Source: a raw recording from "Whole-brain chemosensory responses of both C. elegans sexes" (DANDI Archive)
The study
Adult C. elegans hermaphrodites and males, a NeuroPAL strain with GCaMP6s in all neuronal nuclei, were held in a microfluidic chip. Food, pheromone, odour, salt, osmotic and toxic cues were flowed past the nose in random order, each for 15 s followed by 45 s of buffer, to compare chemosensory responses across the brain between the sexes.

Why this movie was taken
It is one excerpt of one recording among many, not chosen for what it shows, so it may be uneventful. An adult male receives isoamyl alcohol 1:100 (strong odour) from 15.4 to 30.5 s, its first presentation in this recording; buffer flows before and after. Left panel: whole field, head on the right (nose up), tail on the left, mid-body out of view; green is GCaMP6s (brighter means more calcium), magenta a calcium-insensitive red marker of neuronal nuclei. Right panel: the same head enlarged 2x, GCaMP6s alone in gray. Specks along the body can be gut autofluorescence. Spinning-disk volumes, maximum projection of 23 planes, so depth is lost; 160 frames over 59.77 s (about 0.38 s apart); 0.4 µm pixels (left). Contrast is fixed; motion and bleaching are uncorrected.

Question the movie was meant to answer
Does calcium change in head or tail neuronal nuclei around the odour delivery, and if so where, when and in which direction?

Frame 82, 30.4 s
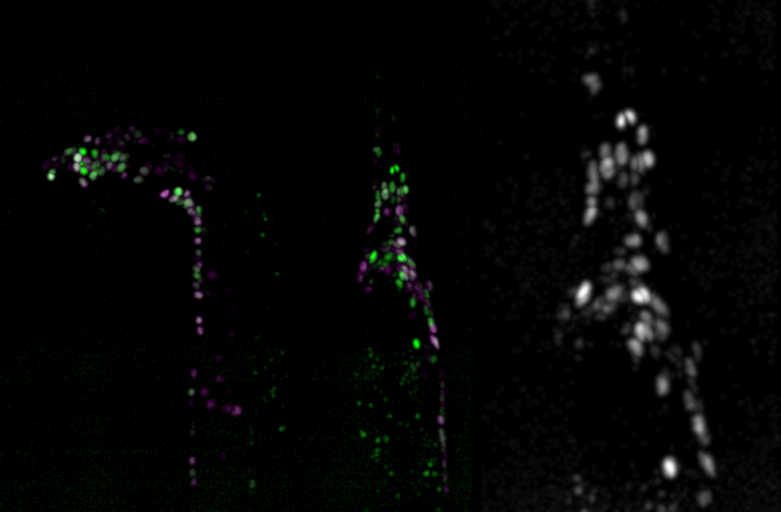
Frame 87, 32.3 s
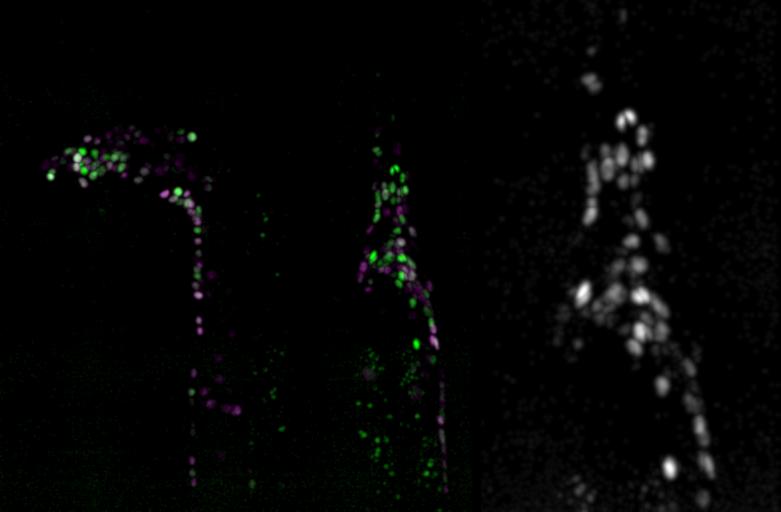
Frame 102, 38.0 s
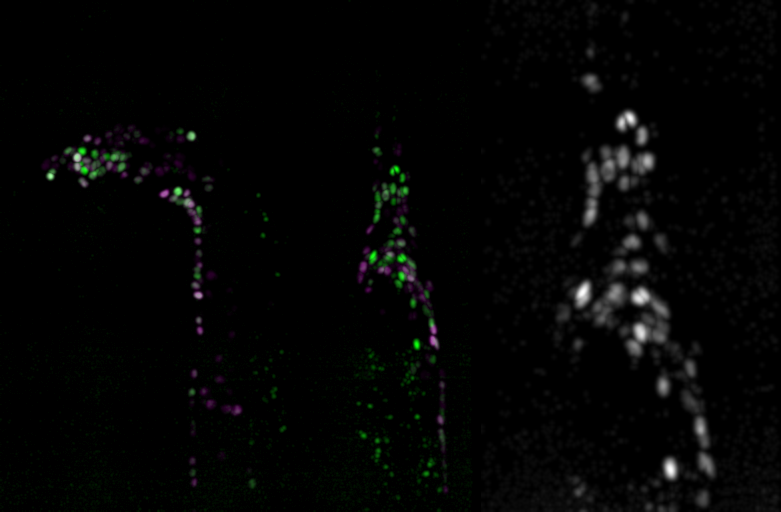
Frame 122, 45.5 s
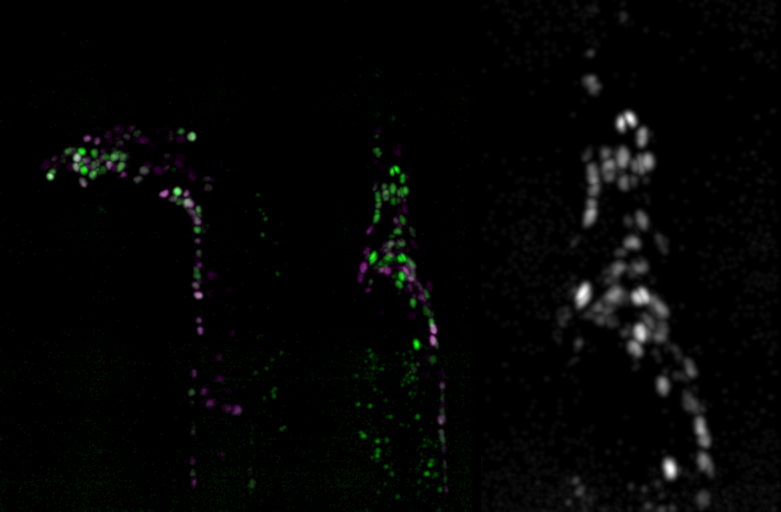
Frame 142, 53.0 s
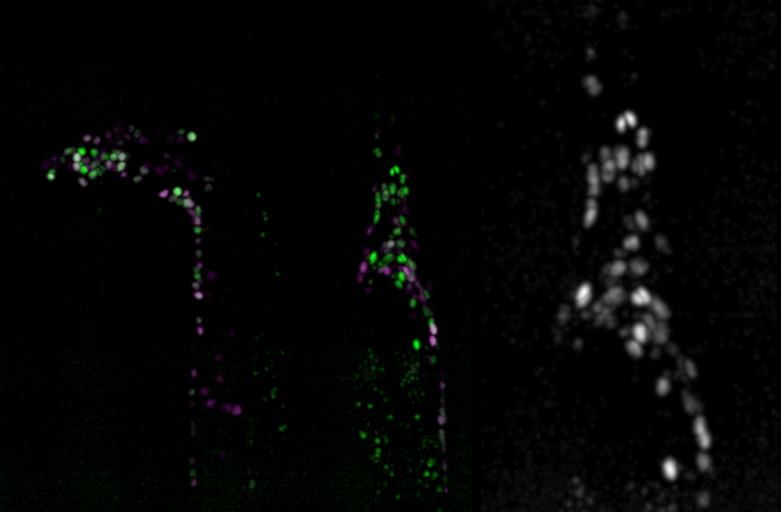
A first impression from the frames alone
Candidate odour-OFF neuron: dark during odour, on about 1.5 s after removal, slow decay over 20 s. Seen: in the nominal calcium-insensitive marker the nucleus stays dark through the pulse apart from a slight flicker at delivery. It starts up between 31.2 and 32.0 s, peaks near 33.5 to 34.5 s at roughly ten times its earlier level, and is at about a quarter of peak by 53 s. GCaMP at that spot, where a steady nucleus overlaps it, rises only about 15%. Established: isoamyl alcohol hyperpolarizes AWC, and calcium rebounds on removal. Inference: an AWC-type OFF cell or a direct partner. It starts while the spontaneous state cells are falling and it did not follow their onset, so it separates from that group. A flow-change response is possible because it flickered at delivery.

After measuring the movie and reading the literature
A head neuron fires when odour is removed
In one trial of one male worm, a single unidentified head neuron stayed almost silent while a strong odour was present and brightened about tenfold roughly one second after it was washed away, which is most likely the already known "odour-off" response of a smell neuron.

Two tests that would settle this could not be run: the nucleus was not identified, and later odour removals in this worm are outside the excerpt. What follows rests on one nucleus and one removal.

That nucleus, in the posterior head ganglia of a male, was at floor through buffer and odour (2.23±0.08, then 2.38±0.16). It began rising between 31.2 and 31.6 s, about one second after the nominal switch, peaked at 33.8 s at 7 to 10 times baseline, and decayed with a time constant near 10 s. Motion was at most 0.3 px, the spot was unsaturated and no frames repeat. The depth projection can merge overlapping nuclei, and a weaker lobe beside it did the same thing; it could not create a tenfold rise without motion. The excerpt hides whether the cell also fires at other times. The first reader's description holds, except that green rose about 40%, not 15%, and the magenta channel is not calcium-insensitive. The channels are probably exchanged, so the signal is calcium (inference).

The event falls inside a spontaneous network switch. Of 18 spots that rise across removal, 13 begin before it and take 4.5-11 s; the candidate is the only head nucleus that starts after it and rises within 2 s. It also ignored the earlier switch at 7-10 s. Against odour-locking, two soft, perhaps gut, bodies start in the same second, and sharp head events do occur at unrelated times (2 of 14 sharp events), so coincidence has a chance near one in ten. A valve response is less likely: the delivery flicker is one fifteenth of the removal response, and 0 of 2 copper and sorbitol worms pass the OFF test.

By eye, both other isoamyl alcohol males have a head cell stepping up at 31.2-32 s, but only one passes the fixed test, and amid a wider change. The food-supernatant male has one cell that rebounds 1.5 s after removal. This is repetition of a response type, not of an identified neuron.

The natural explanation is OFF rebound of an isoamyl-alcohol sensory neuron. AWC removal currents have a latency of 1.25±0.35 s, and at 1% AWB also falls on addition and rises on removal (PMC8600271). The first reader named only AWC; AWB is a serious alternative, although another study saw AWB rise during the odour (PMC8830790). A partner interneuron is possible. No fall during odour could be measured.

The source paper was not openly readable. The observation is real and probably an ordinary, known response.

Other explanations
1. Spontaneous or network-state cell (about 16%). For: state cells flip at the same time, t50 30.8-32.3 s; sharp spontaneous events occur. Against: 13 of 18 risers begin before removal and are slow; several were high at 0-5 s while the candidate was at floor. A cell firing only briefly at state onset is not excluded.

2. Direct or indirect partner interneuron of an OFF cell (about 15%). For: AIB and RIM are suppressed by isoamyl alcohol (PMC8830790). Against: very flat baseline, fast rise. Not excluded.

3. Flow or valve response (about 7%). For: small flicker 0.8-1.1 s after delivery. Against: about 0.9 against 14, and the weaker lobe lacks it; 0 of 2 copper and sorbitol worms have a cell passing the OFF test. The OP50 OFF cell could be read either way.

4. Optical or motion artefact (about 2%). Shifts at most 0.3 px; neighbours fall as it rises. Two large soft bodies at (367,374) and (416,395), perhaps gut, start within the same second as the candidate; the first also pulses near 16.5 s, matching the flicker. Both pulse again at 47-49 s when the candidate does nothing, and lie about 48 µm or more away.

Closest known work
Nearest: PMC8600271 (passages opened). Isoamyl alcohol gives AWC outward current, and removal gives inward current after 1.25±0.35 s (at 0.01%); 1%, the dose here, lowers AWB calcium and removal raises it. Same: odour, sign, latency, and dose for AWB. Differs: identified cells in glued animals, not an unidentified nucleus in a pan-neuronal male recording. Left as new: only that an OFF cell is visible in one male trial.

PMC8830790 (passages opened): AWB rises during isoamyl alcohol in their conditions; it cites AWC suppression and rebound at low dose and AWB activation on removal at high dose; AIB and RIM are suppressed by the odour.

PMC3426523 (abstract only): model of AWC calcium falling on odour and rising transiently on removal.

PMC7081613 (searched inside): head-neuron position dataset; the passages returned had nothing on odour responses.

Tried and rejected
- A strict OFF test (12 s stable baseline, step) gave hits near both valve times and at state switches in the isoamyl alcohol worms, so counts alone do not prove odour-locking.
- The sharper test with shifted times gave 3 hits in the main movie at 30.5 s (the candidate and two soft bodies), 3 at 15.4 s, 2 at 32 s, 0 at the other twelve times. In 0403m3 hits spread over 25-34 s; in 0701m3 (432,255) failed it; sorbitol gave single hits at 21-25 s, so the test is not free of false hits.
- A count of sharp rises at any time found 14 in the main movie, 4 of them at 15-20 s and 2 at 30-35 s. The 4 at delivery lie in the head (16.9-17.7 s) and may be odour-ON cells.
- Fold change in the two channels was indecisive (3.6 against 3.0; magenta larger in 58%), so the channel-swap inference rests on slopes and individual cells.
- Matching cells between worms by position was not reliable in a projection.

